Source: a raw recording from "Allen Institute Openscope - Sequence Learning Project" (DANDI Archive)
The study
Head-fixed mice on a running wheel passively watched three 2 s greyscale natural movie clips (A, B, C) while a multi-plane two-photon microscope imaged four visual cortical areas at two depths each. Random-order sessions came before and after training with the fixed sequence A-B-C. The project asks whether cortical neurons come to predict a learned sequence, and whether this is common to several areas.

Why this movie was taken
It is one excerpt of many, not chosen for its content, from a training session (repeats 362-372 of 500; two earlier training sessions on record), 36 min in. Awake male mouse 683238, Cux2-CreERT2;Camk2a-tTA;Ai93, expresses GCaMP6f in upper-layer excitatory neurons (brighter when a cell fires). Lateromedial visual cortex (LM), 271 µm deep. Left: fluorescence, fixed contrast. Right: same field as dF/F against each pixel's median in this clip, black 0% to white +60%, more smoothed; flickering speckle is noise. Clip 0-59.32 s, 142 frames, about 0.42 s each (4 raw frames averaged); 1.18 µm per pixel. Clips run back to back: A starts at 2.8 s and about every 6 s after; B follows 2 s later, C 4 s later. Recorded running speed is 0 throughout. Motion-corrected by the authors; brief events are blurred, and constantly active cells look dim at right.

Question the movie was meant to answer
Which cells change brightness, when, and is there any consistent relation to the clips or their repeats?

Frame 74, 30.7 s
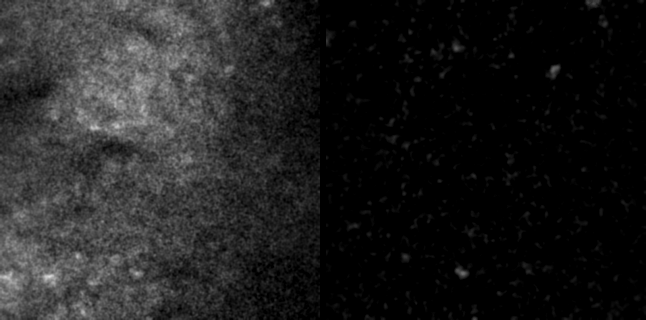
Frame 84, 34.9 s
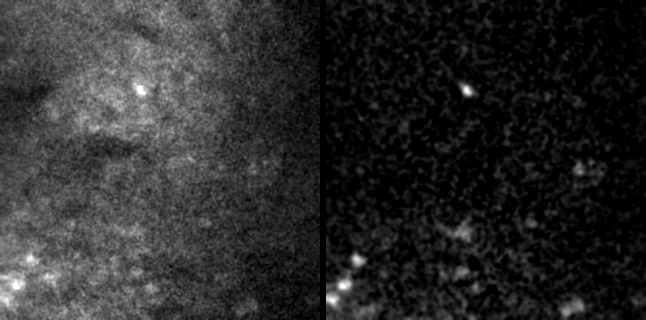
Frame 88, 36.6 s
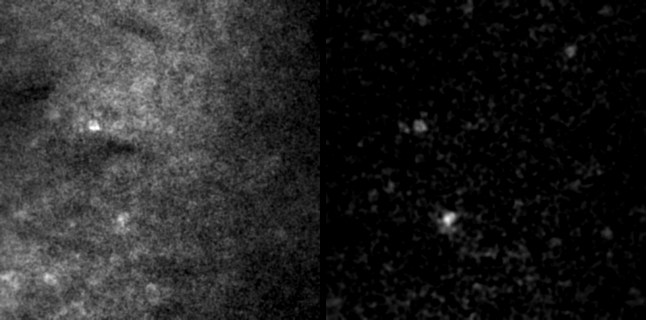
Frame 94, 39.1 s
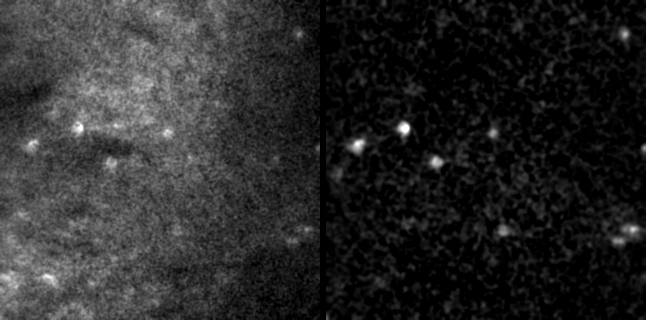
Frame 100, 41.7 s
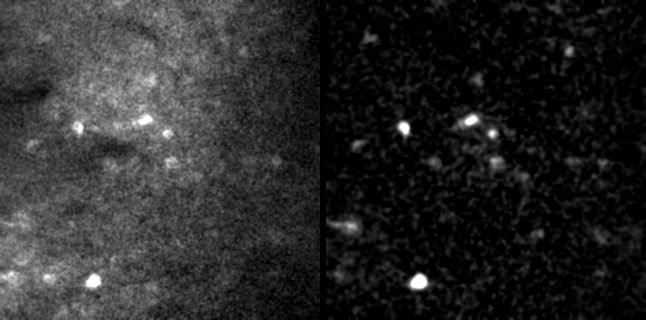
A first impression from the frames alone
The active population is replaced near 36-37 s without recorded running. Frames: the right-hand left-centre soma is visible in raw fluorescence in most frames up to 37.0 s, even when its dF/F is near zero (8.4, 28.6 s). It is lost from about 38.7 s, while its left neighbour is active repeatedly from 37.0 to 59.3 s. Most cells prominent in the first six cycles fall silent together. Inference: this may be a change of internal state that redistributes excitability, or a small axial shift exchanging neighbouring somata. Loss of resting fluorescence favours a shift, unless that cell fired tonically and then stopped. Clip order and running did not change, so the background does not explain it.

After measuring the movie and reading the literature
Different visual neurons take over within one minute
In one minute-long recording from a still mouse watching the same three clips over and over, 46 of 54 repeatedly active neurons fired almost only before or almost only after about 36 seconds; the cause is unknown, and a slight change of focus seems too small to explain it but cannot be ruled out.

First, what could not be tested: without a z-stack, the second LM plane or eye and pupil video, the cause of this change is open.

A still mouse watches the same six-second sequence about ten times. Of 54 repeatedly active spots in upper-layer LM, 46 fire almost only before (25) or almost only after (21) about 36 s. The cut stays at 35.7-36.6 s across 12 detection thresholds and beats every independent shuffle. It is not just slow decay: at matched separations, activity is much more alike within an epoch than across the cut (0.34 against 0.02 at 8.7 s). The named pair does exchange.

Two parts of the description need correcting. The early cells do not fall silent together; their last events span 11-37 s. Onsets look more concentrated, but only at p=0.052. And the right-hand soma is not lost: its baseline sinks over some 25 s, as after tonic firing, and it remains a small local peak.

The reader leaned towards a focus shift. I judge that unlikely as the main cause (about 12%), but some results favour it. Quiet-frame contrast falls slightly in early cells and rises slightly in late cells, a significant difference (p=0.0013), and the background dips after the cut and recovers only mostly. A small shift and residual subthreshold activity would both do this. Against a large shift, the contrast change (0.010) is under half that between sessions (0.023), more than half the silent cells stay faintly visible (29 of 46, where about a quarter would by chance), both named somata are bright together in frames 89-90, and a steadily bright neighbour is unchanged.

Nor is it clearly exceptional. The matched-lag contrast peaks at 0.20 here and at 0.06-0.19 in five other movies. Two of those five show a split beyond shuffles, one with running; three do not, including the same mouse's AM. Frame averaging and the display cannot create a lasting split, but a 59 s excerpt can make cells look exclusive that fire at other times.

Arousal or small movement, gaze and ordinary drift remain as drivers, none measured. The nearest known work, PMC8376248, reports that well under half of active visual neurons are shared between two sessions, fewer in short recordings. What is left as new is one dated split within a minute of repeated clips. The record does not report it. A real but modest new case of a known kind.

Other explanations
1) Axial shift exchanging cells, the reader's favoured reading: about 12% as main cause; a slight shift contributing is quite possible. For: opposite-signed contrast changes (p=0.0013), background dip, adjacent pair. Against: small size of the change relative to between-session change, co-visible pair, unchanged steady soma, staggered losses. The background metric is blunt: 30% admixture of another session left it unchanged.
2) End of tonic firing as the reason for the right soma's dimming: about 75%; gradual over some 25 s.
Drivers of real turnover, none tested: 3) arousal or small body movement, about 35%. For: more active cells at 35-44 s; neuromodulator and pupil changes occur during stillness (PMC5105162). Against: nothing measured. 4) Gaze shift, about 20%: between-cycle correlation 0.111 within early, 0.136 within late, 0.006 across, but cycle separation is not matched. 5) Ordinary drift or sparse activity in a short excerpt, about 35%. For: lag-matched contrast only slightly above other movies and high local turnover everywhere. Against: 0.34 v 0.02 at matched lag.
6) Duplicate frames or lateral motion: excluded. Averaging 4 frames (0.42 s) and dF/F display cannot create a lasting split: the tests use the left fluorescence panel. Excerpting to 59 s can: "early" and "late" mean only within this excerpt, and cells may have fired before or return after it.

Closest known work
NEAREST: PMC8376248 (opened; Long-term stability of cortical ensembles): mouse visual L2/3; about 42% (spontaneous) or 37% (evoked) of active neurons common between two sessions; overlap rises with recording length, plateau near 3 min, in same-day sessions of 10 s to 10 min. Same: many active cells differ between short recordings, with z displacement considered. Differs: gratings or blue screen, whole sessions, no dated change-point. Left as new: only a dated split within one minute under repeated clips, in one excerpt.
PMC9481246 (opened): responses to repeats of a natural movie are most similar when pupil and running change least. Differs: electrophysiology, behaviour measured.
PMC8397750 (opened): trial-to-trial and week-to-week variation in natural movie responses in V1; no one-step switch in passages read.
PMC5105162 (opened): adrenergic and cholinergic activity tracks pupil in stillness; axons, not exchange of active cells.
PMC11015011 (opened): onsembles/offsembles, stimulus-linked, half a second.
PMC8853659 (opened): human MEG; background only.
PMC8397766 (abstract only): drift to movies across weeks.

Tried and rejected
Correlating background with templates from first and last frames gave steps in every movie because frames were compared with templates containing them; replaced by disjoint blocks. Background principal components were dominated by halos of bright cells. Steady-cell change at 36.8 s was near typical (rms 0.60, median over cuts 0.54, maximum 0.78 at 44.3 s): weak evidence. The background metric failed its positive control up to 30% mixing. Duplicate merging removed no spots (93 before and after), so halos or dendrites may be counted as cells. Matching to rec_16014908: 12/46 early and 4/27 late spots active there; shows only that some of each group fire in that nominal plane; the named left and right somata showed no clear activity there. One search was refused at the limit. My first draft said the background returned to earlier similarity and that quiet contrast barely changed; a check and a re-reading of a check narrowed both.

